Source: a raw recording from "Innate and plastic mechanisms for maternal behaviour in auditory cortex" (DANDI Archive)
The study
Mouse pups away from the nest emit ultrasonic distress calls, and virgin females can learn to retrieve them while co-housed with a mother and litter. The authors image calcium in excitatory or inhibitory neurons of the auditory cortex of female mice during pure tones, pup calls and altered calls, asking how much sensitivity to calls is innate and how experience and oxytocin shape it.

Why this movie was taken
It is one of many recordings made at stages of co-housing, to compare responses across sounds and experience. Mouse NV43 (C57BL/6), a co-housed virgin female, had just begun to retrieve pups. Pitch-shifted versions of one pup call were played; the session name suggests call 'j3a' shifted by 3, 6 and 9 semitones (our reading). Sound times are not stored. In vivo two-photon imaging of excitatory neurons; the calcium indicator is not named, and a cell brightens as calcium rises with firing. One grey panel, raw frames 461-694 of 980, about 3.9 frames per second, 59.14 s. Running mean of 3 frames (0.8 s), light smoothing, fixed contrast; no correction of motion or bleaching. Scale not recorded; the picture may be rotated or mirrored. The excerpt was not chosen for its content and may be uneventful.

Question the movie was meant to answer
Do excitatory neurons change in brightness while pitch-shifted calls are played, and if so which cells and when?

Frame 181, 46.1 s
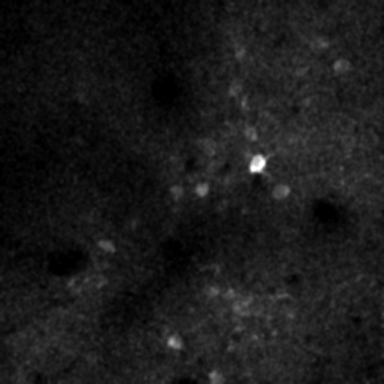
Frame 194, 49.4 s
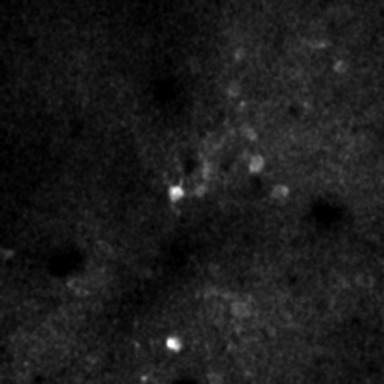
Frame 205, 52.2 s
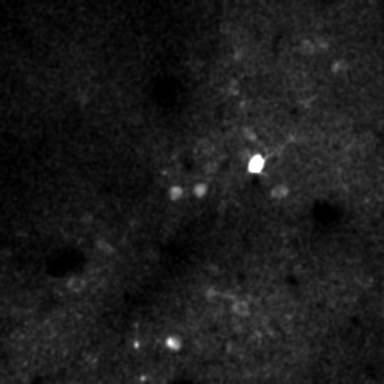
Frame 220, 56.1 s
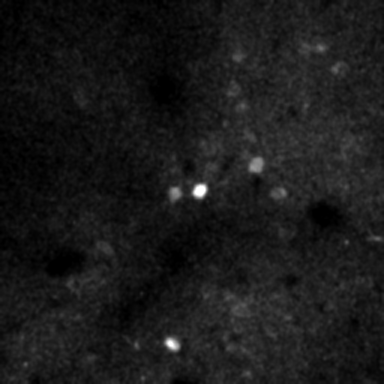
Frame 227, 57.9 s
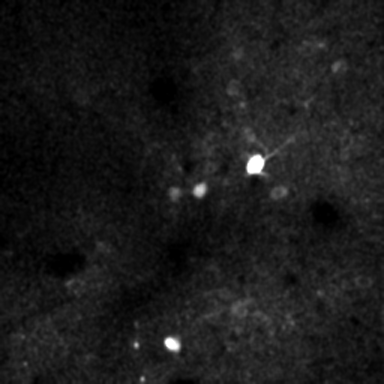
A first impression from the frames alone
Three distant neurons may burst in the same order three times in the last 17 s. The notes call these bursts staggered, but lined up they repeat an order. The lower-field soma rises near 42.5-43.0 s, then the inner central neuron (peak 44.0 s), then the right-of-centre neuron (46.1 s). The order repeats at about 47, 50.4 and 51.7-52.2 s, and again at about 53.5, 54.8-55.3 and 57.3-57.6 s. The lags are seconds long and variable, too slow for direct synaptic relay, so a slowly travelling or rotating network state would be the inference. The order is absent earlier: near 35 s the inner cell bursts without the right-of-centre cell, whose 39 s burst has no lower-field burst just before it. A small right-of-centre event at 43.0 s also breaks the pattern. Three cells firing once per round have only two cyclic orders, so chance is a serious rival.

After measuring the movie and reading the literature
Repeated three-neuron order is compatible with chance
Three brain cells in the hearing area of a mouse lit up in the same order three times in a row, but about one in ten randomly time-shifted versions of the recording gives some trio an order as tight, and the same three cells do not keep it in two other recordings.

What could not be run comes first: the full 980 frames, deconvolution of raw data and recordings in silence were not available, so whether the order continues is untested, as is any mechanism.

The bursts are real. In 3 of 3 rounds between 42.8 and 57.3 s, three excitatory neurons in auditory cortex of NV43 brighten in the order lower-field, inner central, right-of-centre. The order holds up to a 600-unit threshold, fails at 1000, and survives 0.26 s onset jitter in 91 % of draws. The small right-of-centre rise at 42.5 s fits the cycle rather than breaking it. Averaging over three frames could turn near-ties around but could not produce lags of seconds.

Is it more than chance? Three busy cells can cycle in only two directions. Treated as a triplet fixed in advance, this one would be nominally significant: P is about 0.02 for net direction, run length and tightness. That counts against my reading. But the triplet and the window were chosen by looking. Allowing for all triplets, shuffled data match the run in 25-28 % of cases over all active regions and 10-11 % over large somata, and match its tightness in 10-12 %. It is the tightest triplet in the movie, yet not beyond what selection gives.

Replication decides. Two other recordings show the same field and cells, and the order repeats in 0 of 2. Their longest runs equal the shuffle medians; pooled transitions lean backward, 20 to 10, without significance (P 0.093), and the net over all three movies is +1 (P 0.95). A lasting sequence would have been detected in 76 % of simulations, but a brief state could escape.

Sound is a natural external organiser. A fourth neuron, at (234,130), rises just after multiples of 40 raw frames (10.24 s) in 10 of 12 events over two movies: 4 of 6 here, 6 of 6 in the other. Corrected for choice of cell and period, P is 0.026. That this is the sound clock is inferred, since sound times are not stored. The triplet is not significantly locked to it, although some lower-field bursts may be evoked.

The nearest paper opened is PMC10781645, slow sequences in hundreds of entorhinal cells, not observed in visual cortex. The record's abstract does not discuss burst order; the source paper could not be read. I conclude that the order is visible, is compatible with chance after selection, does not repeat, and does not support a travelling or rotating network state. Nothing new is established.

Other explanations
1) Transient slow sequence or rotating state for those 17 s: not excluded, about 8 %. For: nominal P about 0.02 and the tightest triplet. Against: corrected P about 0.1, variable lags, 0 of 2 repeats.
2) Sounds in a repeating order, each driving a different cell: about 10 %. A candidate sound clock exists: the neuron at (234,130) rises 1-3 frames after multiples of 40 raw frames (10.24 s) in 10 of 12 events, 4 of 6 here and 6 of 6 in rec_15981045. Selection-corrected over 10 cells and periods P = 0.026. Against: the two off-clock events here, in this movie alone p = 0.064, and best-fitting period 10.0 frames, a submultiple of 40. Sound times are not stored, so that it is a sound clock is inferred. L, I and R are not significantly locked to 40 frames (pooled p 0.88, 0.16, 0.18) and the rounds last about 4-6 s. L has 8 of 23 rises in a 6-frame phase window, post hoc, including 47.2 and 57.6 s, so some L bursts may be evoked.
3) Quasi-regular bursting of independent cells: part of the chance account; interval shuffles give nearly the same P as shifts.
4) Motion, focus, splice or saturation: about 2 %. Bursts are cell-specific.

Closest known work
Nearest: PMC10781645 (opened at passages), minute-scale oscillatory sequences in medial entorhinal cortex. Same: slow ordered calcium activity without topographic travelling waves, tested against shuffles. Differs: hundreds of cells, many cycles, frequencies below 0.1 Hz; similar sequences were not observed in visual cortex. Left as new here: nothing established.
PMC9534770 (opened at passages): ongoing and sound-evoked assemblies in mouse auditory cortex; co-active groups, no seconds-long order in passages read.
PMC6968873 (opened at passages): correlated spontaneous activity in mouse auditory cortex across weeks; correlation networks, not order.
PMC3689151 (abstract only): repeating spike sequences in CA3 ex vivo, millisecond precision.
PMC2599887 (abstract only): significance of precisely repeated synaptic patterns; bears on the chance problem.

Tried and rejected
Drift, duplicates and saturation do not explain the bursts. The 3-frame running mean cannot create seconds-long lags, but it makes R 42.5/L 42.8 and R 57.3/L 57.6 ties; jitter tests in a check. The excerpt is 234 of 980 raw frames and cuts the last round at its edge, so continuation is unknown.
L, I, R locking to 40 frames: not significant. All events pooled: no strong common period (largest z 4.7, uncorrected).
My claim that such runs are ordinary in other movies is narrowed: three rounds within 18.1 s occur in 2 triplets of rec_15981045 and 1 of rec_15981041, each including a small spot rather than only large somata; among somata alone there is none, and there the null for 17.5 s was only 4.8 % and 0 %. NV50 has one of 12.8 s, with a null of 78 % for the 17.5 s criterion.
Not done: deconvolution, full 980 frames, silence; not available here.

